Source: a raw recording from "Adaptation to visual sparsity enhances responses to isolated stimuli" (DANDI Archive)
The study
The authors use two-photon imaging of genetically targeted neurons in the motion-vision pathways of living, head-fixed Drosophila viewing light and dark patterns. They ask how these neurons adapt to stimulus sparsity, that is, whether contrast changes are rare and isolated or dense.

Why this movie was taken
It is one of many recordings across cell types of the ON (brightening) and OFF (darkening) pathways, not chosen for what it shows. It films Mi1, ON-pathway medulla cells, in one optic-lobe plane of a female aged 2-7 days (genotype listed as +;UASGC6f;R19F01). GCaMP6f is brighter when calcium is higher. Top panel: fluorescence. Bottom panel: difference from each pixel's median in this clip (grey none, white brighter, black dimmer). The clip is one minute, starting 0.9 min into a 7 min recording: 195 frames, each averaging 4 raw frames, about 0.31 s apart at the stated 13 frames/s (the file also carries a conflicting rate of 3). Background was subtracted per frame, the image smoothed and contrast fixed. Spatial scale, stimulus identity and stimulus times are not recorded. Paired black and white edges may be tissue motion, faint stripes stray stimulus light, and speckle photon noise. The view may be rotated or mirrored.

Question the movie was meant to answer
Does calcium in Mi1 neurons change while the fly views visual stimuli, and if so where, when and in which direction?

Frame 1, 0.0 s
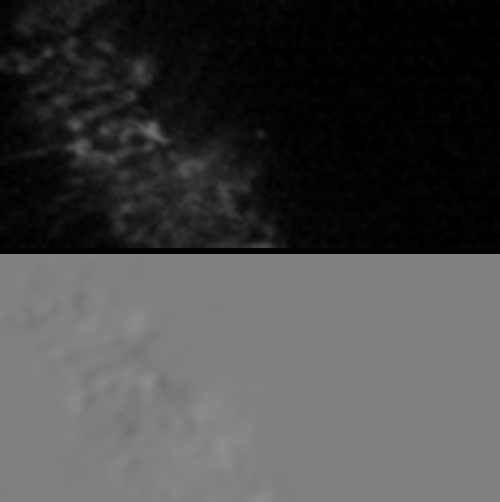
Mi1 neurons, the ON pathway's columnar relay, are sitting near their typical calcium level for this clip, with no strong response under way. Labelled neurites form a diagonal band of knots and thin, roughly parallel fibres, probably arbors of neighbouring columns joined by their axons. One fine process leaves a bright knot on the band's flank. I cannot assign medulla layers from this view, and the dark region beyond holds almost no labelled tissue.

From other work, each medulla column contains one Mi1, which samples one point of visual space. Brightening hyperpolarises photoreceptor-driven L1 cells; they release less glutamate, whose inhibition through GluClα channels is lifted, so Mi1 depolarises and calcium enters. This is not the only route: GABAergic inhibition through Rdl also supports ON responses, and losing GluClα in single cell types leaves them intact [PMC6845231]. Mi1 is cholinergic and, with Tm3, makes most of the synapses onto direction-selective T4 cells [PMC5435463]. GCaMP6f should therefore brighten with light increments in a column's receptive field, and the study asks how such signals adjust when contrast changes are rare or dense.

Now the difference panel is almost uniformly grey, with slight increases in a few patches along the band's edge and faint dark streaks beside them. These could be small calcium differences, but the paired texture fits slight tissue displacement just as well. The brighter knots in the fluorescence panel may simply hold more membrane and indicator, so brightness alone does not mark active columns.

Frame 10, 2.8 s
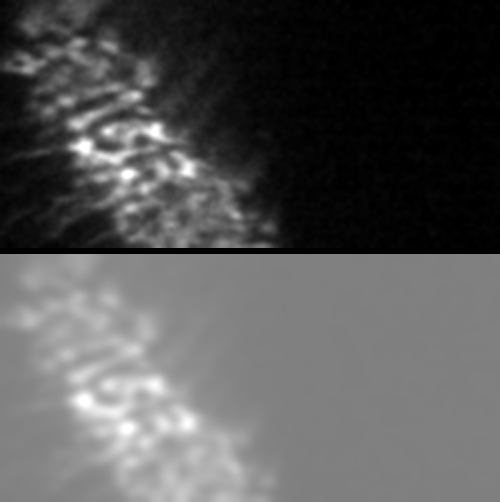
Calcium rises in Mi1 neurons first at one site, then across neighbouring columns in sequence. By 0.6 s a single ring-shaped arbor mid-band brightens alone and stays modestly raised to 1.8 s, so it is probably one column's Mi1 responding to a local brightening. By 2.5 s the upper end of the band is strongly active while the lower end is still quiet. At 2.8 s activity fills the middle and lower band, and the uppermost knots have already dimmed.

Because neighbouring columns view neighbouring points in space, this order fits a bright edge or bar crossing the visual field, or flashes in succession; a single uniform flash fits less well. Each column would depolarise as L1's glutamatergic inhibition lifts. Thin fibres on the flank brighten too, so calcium probably also rises in the axons. Arbors keep their outlines and brighten without matching dark edges, which argues against tissue motion.

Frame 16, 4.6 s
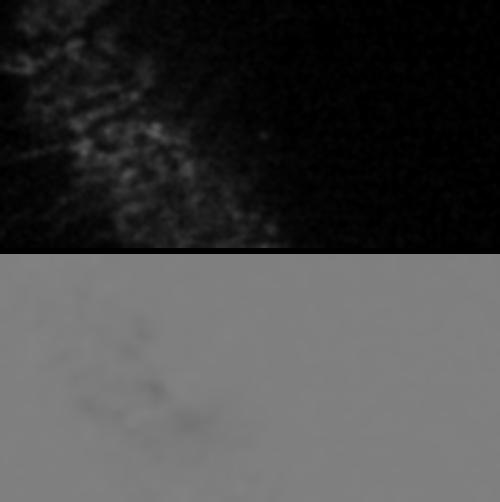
Mi1 calcium falls back as quickly as it rose, and the columns again do not change together. At 3.1 s the mid-band arbors have lost much of their signal while the lower end stays close to its 2.8 s level, so the activity peak has moved further along the band, as a passing edge or bar would predict. By 3.4 s the lower end is fading too, and by 3.7 s most of the band is near its median.

Calcium entry has probably stopped as Mi1 repolarises, with pumps and exchangers clearing the remainder; GCaMP6f's own decay takes a few tenths of a second, so the voltage response may have been briefer. From 3.7 to 4.6 s, mid-band patches sit slightly below median without matching bright edges. Renewed inhibition from L1 after local darkening could cause this dip, but these columns may simply have a median raised by activity elsewhere in the clip.

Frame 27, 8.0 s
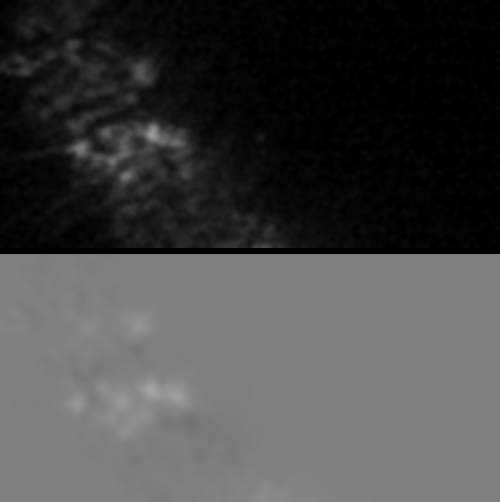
Mi1 neurons now respond in small, separate groups rather than in one wave along the band. After about a second near the median, calcium rises modestly in lower-band arbors by 6.2 s and is largely gone by 6.8 s, when a knot on the upper outer flank brightens. By 7.4 s a compact mid-band cluster is clearly active, though at only about a quarter of its rise in the first wave, and it stays raised at 8.0 s while the tissue just below lies at or slightly under its median.

This order does not repeat the earlier downward sequence, and the flank knot leading the mid-band makes a simple reversed sweep unlikely. Local brightenings at separate points in visual space probably relieve L1's inhibition in different columns at different times, though an edge of another orientation could contribute. The active cluster spans the band's width, from inner knot to outer flank, so calcium may be rising together in several arbors of the same few Mi1 cells. The persistence to 8.0 s suggests sustained or repeated drive, with some indicator decay.

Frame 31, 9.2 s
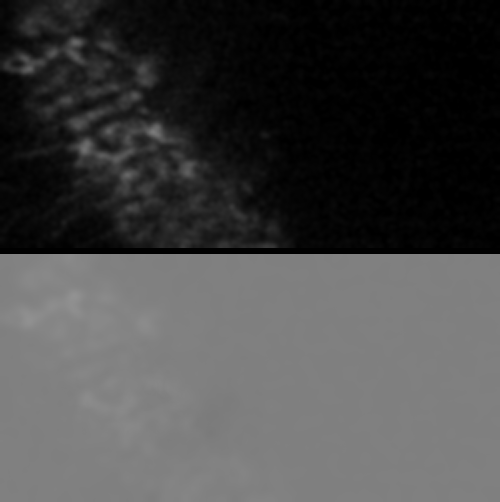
Mi1 activity sweeps the band again, this time in the opposite direction. Calcium jumps in the lower columns at 8.3 s while the upper end stays quiet, peaks mid-band at 8.6 s as the lower columns fade, and is strongest at the upper end by 8.9 s. By 9.2 s only a slight excess remains, mostly at the upper end.

The reversal fits a bright edge or bar crossing the visual field the other way and relieving L1's inhibition column by column. It argues against an intrinsic wave with a fixed direction, and in other work Mi1 responds to either direction, with selectivity arising in T4.

The mid-band cluster active at 8.0 s dims by 8.3 s, then exceeds its earlier level at 8.6 s. These Mi1 cells therefore respond twice within about a second, so the first response did not leave them refractory, though any milder adaptation cannot be judged. Flank fibres beside the active columns brighten too, strengthening the case for calcium entry in axons.

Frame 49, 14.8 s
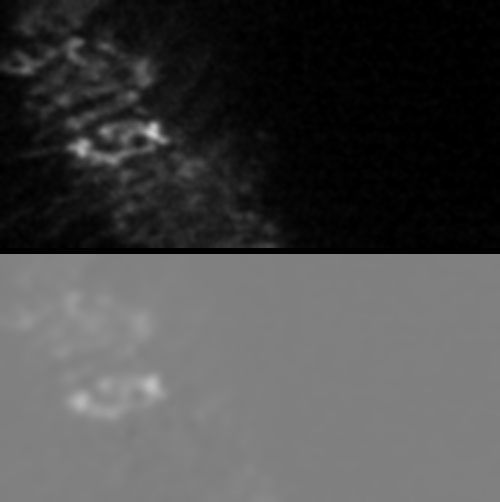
Calcium is now concentrated in one narrow mid-band unit, probably one or two Mi1 cells, while neighbouring columns stay much quieter. Small local responses come first: the pair of knots just below this unit rises briefly at 10.5-10.8 s, and the parallel fibres just above it rise modestly around 11.7-12.3 s and are back near median by 12.9 s. The unit itself then climbs from a slight excess at 12.9 s to a clear response at 13.8 s, loses more than half of it by 14.5 s, and rises again to its highest level yet at 14.8 s, when the upper columns join more weakly.

The unit's inner and outer knots brighten together with the strands linking them, supporting the earlier idea that calcium rises across several arbors of the same cells. Its sharp borders fit column-sized receptive fields, with local brightening lifting L1's inhibition there. Two rises with a fall between them point to repeated brief drive rather than one sustained depolarisation. About six seconds have passed since the last sweep, so the upper columns may be starting another; the fibres between them and the unit have changed little so far, so the unit's own rise could still be a separate local response.

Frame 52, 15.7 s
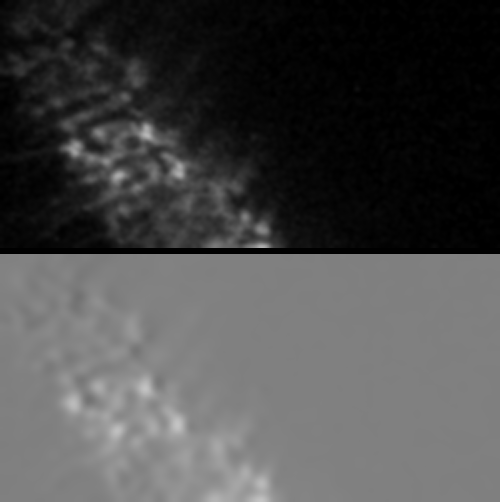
Mi1 activity sweeps down the band again, in the same direction as the first wave. Calcium surges through the upper and middle columns at 15.1 s while the lower end rises far less. At 15.4 s the upper columns fade as the lower ones rise, and by 15.7 s the remaining excess lies in the middle and lower band, including the lowermost knots. The weak upper activity at 14.8 s was therefore probably the start of this sweep.

Both directions have now occurred, and the downward one twice, so a bright edge or bar moving across neighbouring receptive fields remains the best explanation.

The mid-band unit, already active, climbs further at 15.1 s, so neither its calcium nor GCaMP6f was at ceiling. It fades after the columns above it and before those below, as the passage of the sweep alone would predict, so its earlier response has not visibly slowed clearance. The whole band is displaced at 15.7 s by about 2% of the field, making small residual differences in the upper columns unreliable.

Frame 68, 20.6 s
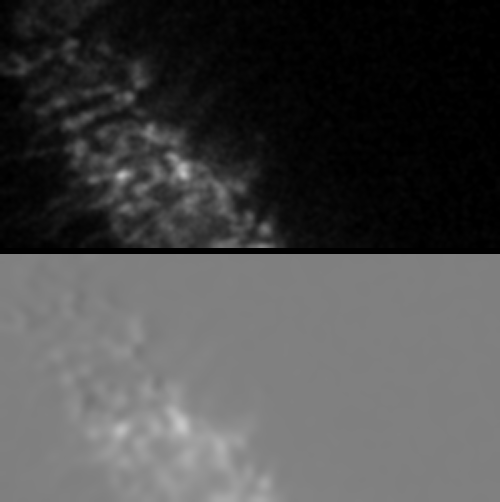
Mi1 calcium clears within about a second of the sweep, stays low for some three seconds, then begins another broad response from the middle and lower columns. By 16.6 s the band is at or just under its median. Small local rises follow: one mid-band unit brightens alone at 17.2-17.5 s while the tissue just below stays slightly dim, and weak mid-band activity returns at 19.7 s.

At 20.3 s the inner and outer knots just below that unit rise first; by 20.6 s they are stronger and the lower columns have joined, while the unit's own knots are still near median. Each pair therefore rises largely together but separately from its neighbour, as expected if knots across the band are arbors of the same column's Mi1 and adjacent columns receive different local brightening.

The upper columns have not been active since the last sweep and are only slightly raised at 20.6 s, so this looks like an upward sweep starting rather than a downward one ending. The shallow dips at 16.6 and 19.1 s could reflect L1's renewed inhibition, or only a median raised by activity.

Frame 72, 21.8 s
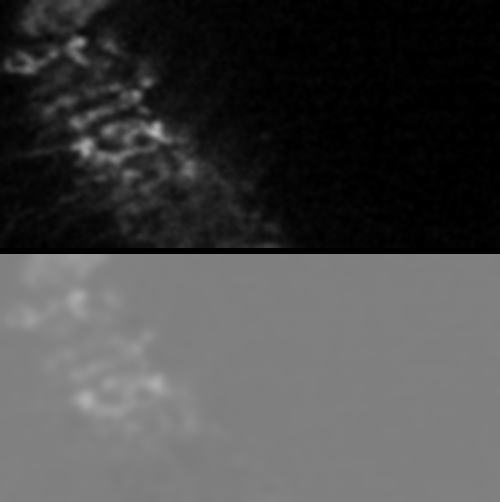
Mi1 activity sweeps up the band, the same direction as the 8.3-8.9 s wave, so 20.6 s was the start of an upward sweep. Calcium climbs steeply in the mid-band at 20.9 s while the lower columns are still raised. By 21.2 s the parallel fibres above are strongly active and the lower columns are fading; by 21.5 s the lowest are near their median. At 21.8 s modest excess remains in the ring-shaped mid-band unit and the uppermost knots. Both directions have now occurred twice, further support for bright edges or bars relieving L1's inhibition column by column.

The ring unit outlasts the fibres above it, although it rose first, so sweep order alone does not set how long the signal lasts. It may receive longer drive, or simply hold more indicator, leaving a larger visible remainder. The thin process joined to its inner knot brightens with it, so calcium probably rises in this cell's axon too.

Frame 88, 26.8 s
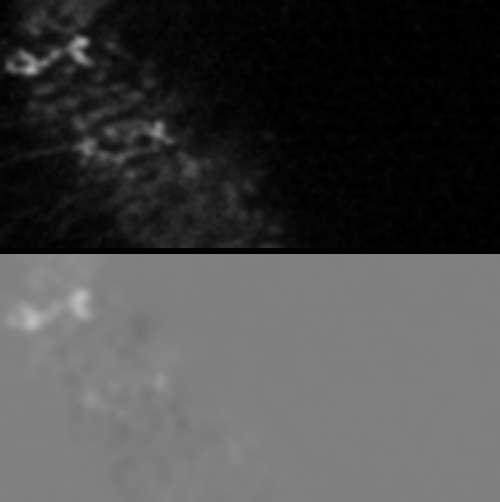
Individual Mi1 columns now respond one at a time. Calcium is back near its median by 22.8 s and stays there through 24.3 s, when faint paired stripes look more like slight tissue shift than activity. The ring-shaped unit then brightens alone at 25.2 s and has largely faded by 25.8 s, when the outer knot just below it rises. By 26.8 s that knot has faded, and a pair of upper knots is strongly active while the ring shows only a small excess.

The upper knots and the strand joining them brighten as one outline, while the fibres just below stay near or slightly under median. They are therefore probably arbors of a single Mi1, linked by its axon. Activity jumps down one column and then far up the band, so local brightenings at scattered visual points fit better than a moving edge, with L1's inhibition lifting in each column separately. The upper response could still be the start of a downward sweep, as at 14.8 s.

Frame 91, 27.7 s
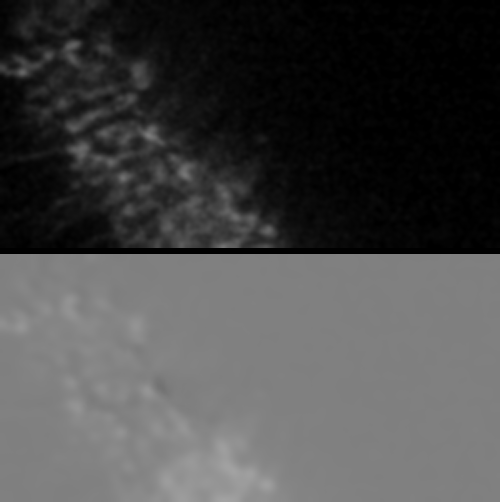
Mi1 activity sweeps down the band for the third time. Calcium surges through the upper and middle columns at 27.1 s while the lower end is raised much less. By 27.4 s the lower columns peak as the rest fade, and by 27.7 s the clearest excess is a broad remainder at the lower end. The upper pair active at 26.8 s may have been the leading edge, but the tissue above it was barely raised, so a separate local brightening just before the sweep remains possible.

The five sweeps alternate in direction and recur about every 6 s. That regularity points to a repeated bright edge or bar relieving L1's inhibition, with scattered local responses in between. The ring unit, which responded alone at 25.2 s, joins strongly, so that earlier response left no lasting block. Inner-flank fibres brighten with their columns, again suggesting axonal calcium. Slight tissue shift at 27.7 s makes small mid-band differences unreliable.

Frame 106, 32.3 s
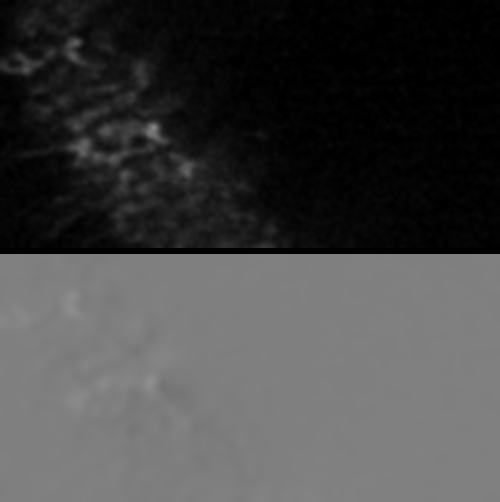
Mi1 calcium clears within about 0.6 s of the sweep, and two adjacent mid-band units then respond separately. By 28.3 s even the lower end is near its median. At 29.2 s the ring-shaped unit is slightly up while the tissue below stays low. By 30.8 s the inner and outer knots just below the ring are active instead; the outer one stays raised at 31.4 s, when the ring sits slightly under its median. By 32.3 s that pair has faded, and the ring and an upper knot show a modest excess.

The 30.8 s response is the most secure, because both knots brighten together without matching dark edges, as expected if one Mi1's arbors depolarise when local brightening relieves L1's inhibition. The ring at 31.4 s is no lower than in earlier quiet moments such as 18.5 and 24.6 s, so it is probably back at rest, and no surround inhibition or local darkening is needed to explain it. The ring's small rises are less certain: paired edges at 29.2 and 32.3 s, and blurring at 30.2 s, suggest tissue shift.

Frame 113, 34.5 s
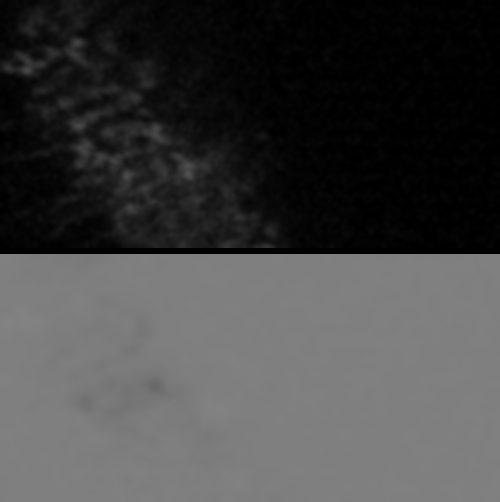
Mi1 activity sweeps up the band, as the alternating pattern predicted. Calcium surges in the lower columns at 32.6 s while those above are still at or under their median, then climbs steeply through the mid-band at 32.9 s. By 33.2 s it is strongest in the uppermost knots as the lower end fades, and by 33.8 s only a faint upper remainder is left. Six sweeps have now alternated in direction about every 6 s, strong support for a stimulus-locked edge or bar rather than spontaneous activity.

The ring-shaped unit loses its small excess of 32.3 s before the sweep reaches it, but at 32.6 s it is only back to its level at 31.1-31.4 s, and the fibres and flank knot above are also low. There is therefore no clear sign of inhibition running ahead of the sweep. After responding strongly, both ring knots sit under median from 33.8 to 34.5 s without matching bright edges, so their calcium is probably truly low. L1's renewed inhibition is possible, but this frequently active unit may simply have a raised median and be back at rest.

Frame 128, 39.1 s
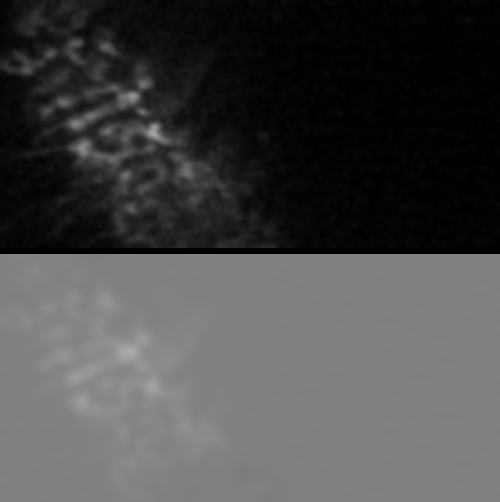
Mi1 neurons stay mostly quiet for nearly four seconds, then a broad response returns on the stimulus's schedule. One local response interrupts: lower-band columns beyond the ring's outer side brighten at 35.4-35.7 s, most at 35.7 s, and little is left at 36.0 s, so a brief local brightening probably released one or two columns from L1's inhibition. By 39.1 s calcium is high in the parallel fibres and their knots and in the ring-shaped unit, modestly raised in the uppermost knots, and at its median in the lowermost ones. This comes about 6 s after the last sweep and resembles earlier downward sweeps near their start, so a seventh, downward sweep is likely, though one moment cannot show direction.

The ring unit stays below median throughout the quiet period, too long for a brief rebound after its response. Its median is probably raised by frequent activity, making this its resting calcium, although sustained darkness maintaining L1's inhibition could also explain it. Its clear response at 39.1 s shows that it remained excitable.

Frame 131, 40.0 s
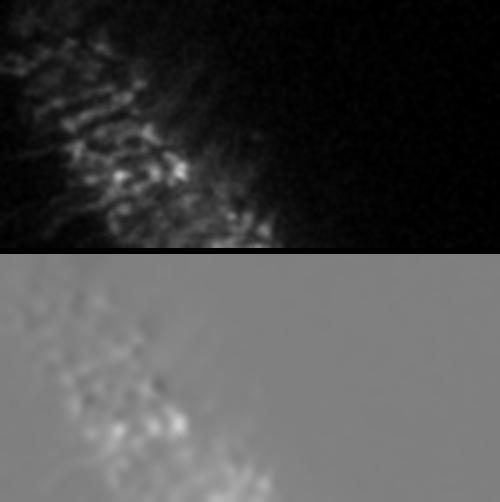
Mi1 activity sweeps down the band, confirming the seventh sweep: the alternation holds and the roughly 6 s interval continues. The response at 39.1 s was only its onset. By 39.4 s calcium surges through the upper and middle columns while the lowermost columns are only beginning to rise. By 39.7 s the upper columns fade as the lowermost knots rise steeply, and by 40.0 s the clearest excess lies in the unit just below the ring and at the lower end.

Fading now largely follows the order of rising. The parallel fibres and ring unit rise first and are near their medians by 40.0 s, whereas the unit below starts later, stays strong through 39.7 s and fades last in the mid-band. Each column therefore probably gives a similar brief response, delayed by when a bright edge or bar reaches its receptive field and lifts L1's inhibition. Inner-flank fibres brighten with their columns, as axonal calcium entry would predict. Paired edges at 40.0 s suggest slight tissue shift, so small upper-band differences are unreliable.

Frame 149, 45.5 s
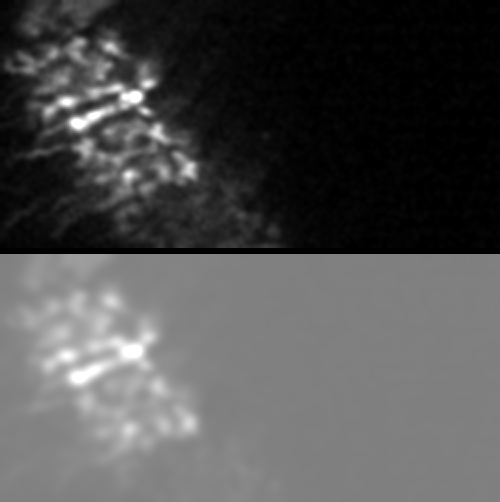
Mi1 neurons clear calcium after the downward sweep, rest, then sweep upward on schedule. From 40.9 to 42.8 s the band lies near its median and the ring-shaped unit below it, as in the previous quiet period, so this is probably the unit's resting level. The parallel fibres just above rise modestly at 43.7 s and are still raised at 44.6 s, probably because weak local brightening lifts L1's inhibition there. The ring stays low meanwhile, as it does when nothing nearby is active, so surround inhibition is not needed.

At 44.9 s the lowermost knots surge while the mid-band and upper columns, apart from the already raised fibres, have barely changed. By 45.2 s the knots below the ring, the ring and the fibres are strongly active, and by 45.5 s the fibres and upper columns are highest, the mid-band is still raised, and the lower end is falling back toward its median. This eighth response, again about 6 s after the last, is therefore the upward sweep the alternation predicts, with a bright edge or bar releasing columns from L1's inhibition in turn. Slight tissue shift cannot explain so large an increase.

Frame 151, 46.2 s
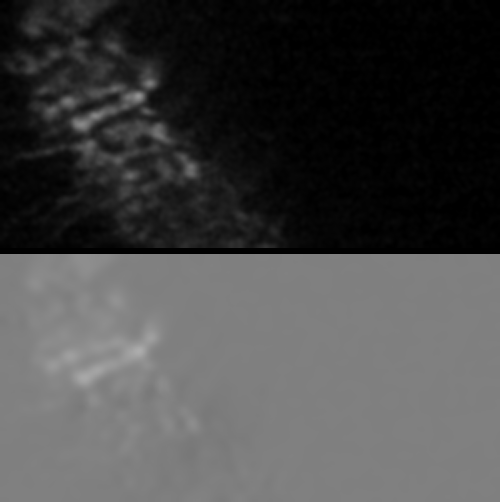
Mi1 neurons are now clearing calcium all along the band, in the order the upward eighth sweep passed. The lower end is already near its median and the mid-band columns lose most of their excess by 45.8 s, while the flank knot above the parallel fibres and the hazy uppermost tissue hold theirs better, as expected if a bright edge or bar released those columns from L1's inhibition last.

The parallel fibres and their knots keep the largest remainder at 46.2 s, although they too dim steeply. They probably started from the highest peak, having been raised since 43.7 s, so slower clearance or longer drive need not be involved. The ring-shaped unit is already close to its median. Calcium entry has probably ended in most columns, leaving extrusion and GCaMP6f's own decay to set this fall.

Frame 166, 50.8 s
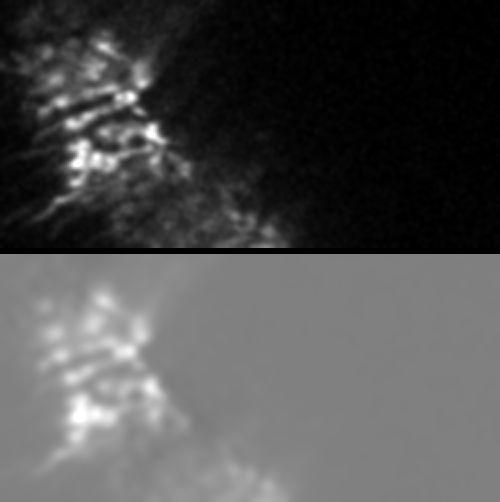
Mi1 neurons fall quiet after the eighth sweep, then respond across the whole band. Most columns clear by 46.8 s; the parallel fibres alone rise again weakly near 47.4 s and 48.3-48.6 s, gone by 49.2 s, probably weak local brightenings. By 49.8 s outer knots, including the flank knot and the one below the ring, sit under their medians. Stronger L1 inhibition in darkness could lower their calcium, but a small focus change could do the same.

Calcium returns at 50.5 s in nearly every column at once, with the lowermost knots highest, and by 50.8 s the upper, parallel-fibre and ring columns are strongly active with the inner knots below the ring brightest. An inner-flank process brightens too, as axonal calcium entry would predict. The alternation called for a downward sweep about a second later, yet here the lowermost knots lead and a weaker stretch separates them from the rest, so one continuous edge fits poorly; several edges or a broader brightening are more likely. The tissue moves no further than in earlier sweeps, and the fibres and ring keep their outlines, so arbors entering the plane cannot be the main cause.

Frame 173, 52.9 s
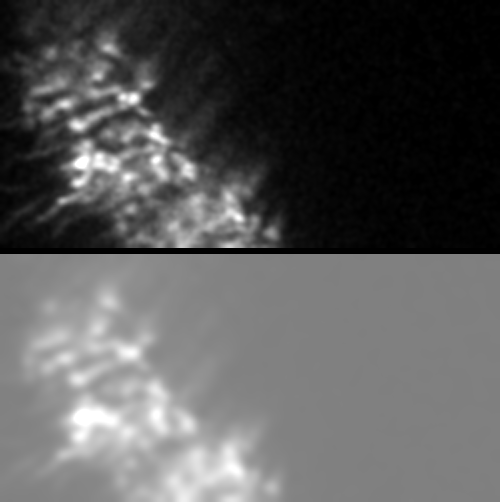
Mi1 calcium stays raised along the whole band for about two seconds, instead of passing as the predicted downward sweep. The columns active at 50.8 s dim only partly by 51.1 s without a lower-band surge following, and through 52.0 s most columns hold several times their resting signal, with the upper parallel fibres and lower end standing out together at 51.7 s. At 52.3-52.6 s the row of knots below the ring takes over while the ring's inner knot falls close to rest, and by 52.9 s nearly the whole band is strongly active.

That row has the same layout as when these columns answered earlier sweeps, and the fibres above keep their place, so its brightening is most likely calcium rather than arbors from another depth. The ring's blurred outline fits a column that is briefly inactive beside bright neighbours, although haze around it leaves a small focus change possible.

Broad or repeated brightening could relieve L1's inhibition in many columns at once. Fly movement may also raise Mi1 excitability, as octopamine does in other work, but behaviour is not recorded here.

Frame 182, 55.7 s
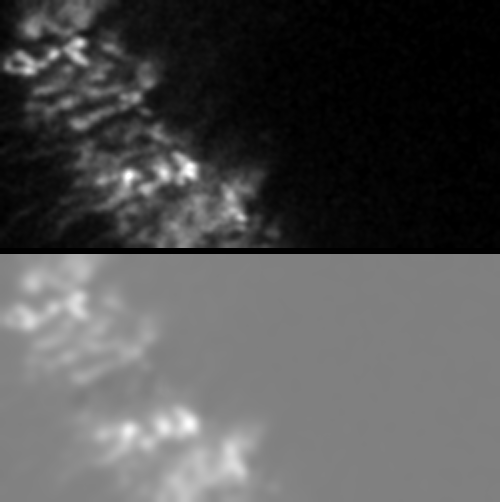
Mi1 columns separated along the band now respond together while those between them stay quieter. At 53.5 s calcium is high in the parallel fibres, an inner cluster below the ring and the lower end; by 54.2 s these have faded while the uppermost chain and the knots farther out below the ring are bright. At 54.8 s the parallel fibres and lower end are high again, then fall, leaving the outer knots below the ring among the brightest at 55.7 s.

This interleaving fits several bright bars or a grating lifting L1's inhibition in alternating sets of columns; dense local flicker could do the same. It makes my earlier suggestion of fly movement less necessary. The fibres keep their place and outline through both responses, about 1.5 s apart, so their calcium truly recovers and rises again. The uppermost chain rises from 53.8 s with the outline it showed in the sweeps at 27.1 and 33.2 s, so it was already in the plane and this too is calcium. Most columns remain above median, perhaps because repeated drive leaves too little time for full clearance, but the ring falls back to about its median by 54.5 s.

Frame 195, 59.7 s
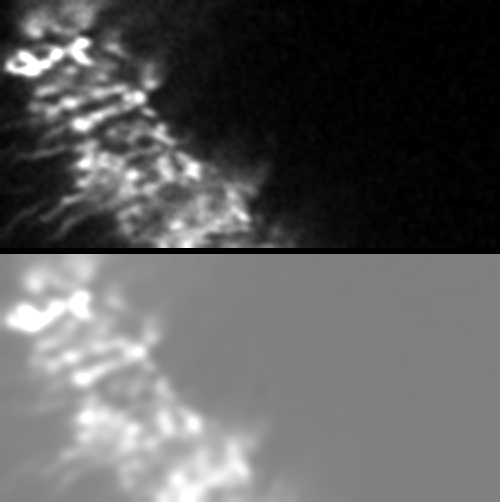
Mi1 columns keep responding in separate groups on top of calcium that stays above median along most of the band. As the outer knots below the ring dim, the parallel fibres rise at 56.3 s and peak at 56.6 s, and they peak again near 58.2 s and 59.7 s, roughly every 1.5 s. The lower end is strongly active at 57.8 s, weaker at 58.5 s and strong again at 59.1-59.4 s. By 59.7 s it has eased but is still well above median, while the uppermost chain, which had already surged at 57.2 s, reaches its highest level and the mid-band and inner-flank axons brighten.

The chain keeps its outline through both surges, so these are real calcium rises. The ring unit stays close to its median until 58.2 s, then roughly doubles its median at 58.8 s and again at 59.7 s, falling back between. It therefore remains excitable, and its long quiet spell weighs against a general rise in excitability as the whole cause.

No 6 s sweep has stood out since 45.5 s. The stimulus has probably changed from isolated edges to denser, local contrast changes that relieve L1's inhibition too often for calcium to clear fully. Without stimulus times, adaptation cannot be judged.

